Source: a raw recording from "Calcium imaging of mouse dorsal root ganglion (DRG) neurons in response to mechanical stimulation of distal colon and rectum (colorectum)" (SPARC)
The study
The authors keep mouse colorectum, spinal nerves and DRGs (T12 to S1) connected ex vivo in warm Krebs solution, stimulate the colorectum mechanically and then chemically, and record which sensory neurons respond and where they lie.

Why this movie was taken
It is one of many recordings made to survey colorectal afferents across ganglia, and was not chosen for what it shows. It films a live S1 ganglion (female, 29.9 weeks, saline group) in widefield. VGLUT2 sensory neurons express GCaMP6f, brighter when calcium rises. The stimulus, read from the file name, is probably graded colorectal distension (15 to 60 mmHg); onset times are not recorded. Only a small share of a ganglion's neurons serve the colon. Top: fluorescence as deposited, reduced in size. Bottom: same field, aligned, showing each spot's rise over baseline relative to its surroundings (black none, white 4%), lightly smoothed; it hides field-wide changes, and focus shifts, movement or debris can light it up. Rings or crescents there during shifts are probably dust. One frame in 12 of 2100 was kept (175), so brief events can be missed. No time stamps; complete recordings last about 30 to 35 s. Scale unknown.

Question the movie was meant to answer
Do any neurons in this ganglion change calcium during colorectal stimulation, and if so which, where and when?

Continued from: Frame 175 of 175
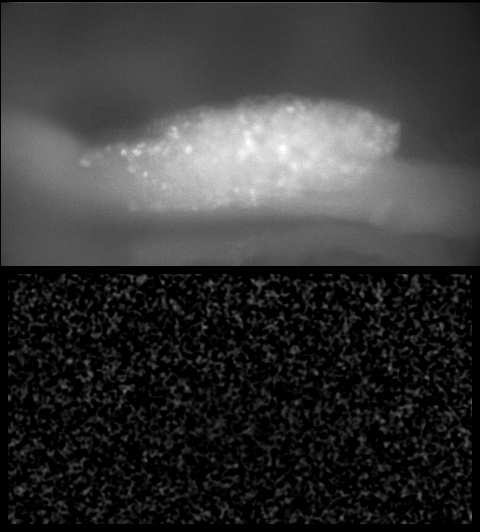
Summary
S1 sensory neurons carry signals from pelvic targets to the spinal cord. When the gut wall stretches, mechanosensitive endings generate spikes; those invading the soma admit calcium through voltage-gated channels and brighten GCaMP6f, until pumps and buffers clear it. Most of this ganglion stayed at rest. Times below assume a complete recording of 30 to 35 s.

One neuron near the blunt end was probably active intermittently, always on the same soma: a transient peaking at frame 8, a burst over frames 29 to 39 (about 5 to 8 s), a smaller one at frames 53 to 56, a rise from frame 60 to a plateau over frames 66 to 78 (about 11 to 16 s) that cleared by about frame 85, a brief burst at frames 100 to 103, and weak events near frames 141, 155 and 160. A mid-ganglion neuron probably fired once, rising between frames 51 and 52 (about 9 to 10 s) and fading by frame 61.

The whole ganglion was displaced four times, from about frames 27, 59, 91 and 124, each for about 24 frames (4 to 5 s) and each move larger than the last. This fits 15 to 60 mmHg distension steps, which lasted 5 s each in an earlier study with this preparation [PMC6513768]. The arcs that came and went with these moves are dust shadows and camera pattern, not calcium.

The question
The movie answers this partly. Two neurons probably changed calcium: one near the blunt end, best seen at frames 8, 30 to 37 and 66 to 78, and one mid-ganglion, at frames 52 to 56. Rises were about 2 to 4 percent and confined to single somata, which movement and debris explain poorly. No other neuron showed a convincing rise, although deep or weakly responding cells could be missed.

If the displacements mark distension, the blunt-end cell fired during part of the first step, most of the second, and only briefly during the third and fourth. It also fired before the first, just after the first ended and after the last, so its activity was not clearly locked to them; about one in ten arbitrary time shifts of its trace would match as well. The mid-ganglion cell fired as the first displacement was released, but not at the other three releases. Distension therefore remains possible but unproven as the cause, and without a pressure record the timing is an inference.

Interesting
1. Ganglion displacement may serve as a built-in record of the stimulus. In an L6 ganglion of this series, six strongly responding somata rose in four similar displaced periods at the same spacing, while a mucosal shear recording showed no displacement. Confidence is fairly high that the moves mark distension, lower for exact onsets. Test: log gut pressure with every frame.

2. The blunt-end neuron was active in episodes of unequal length, strongest in the second displacement and weak in the larger third and fourth, the reverse of simple pressure coding. A cell in the same place also fired in another recording of this ganglion, during, between and after displacements, which favours intermittent ongoing firing, perhaps modulated by the gut. Confidence is moderate. Test: long recordings without distension, then repeated steps, then with the nerve cut.

3. The mid-ganglion neuron rose abruptly as the first displacement reversed and decayed without a plateau, while the blunt-end neuron was active too. It could be a response to release, a tug on the nerve or coincidence. Confidence is low, with one event. Test: repeat releases at each pressure, and displace the ganglion by measured amounts without gut stimulation.

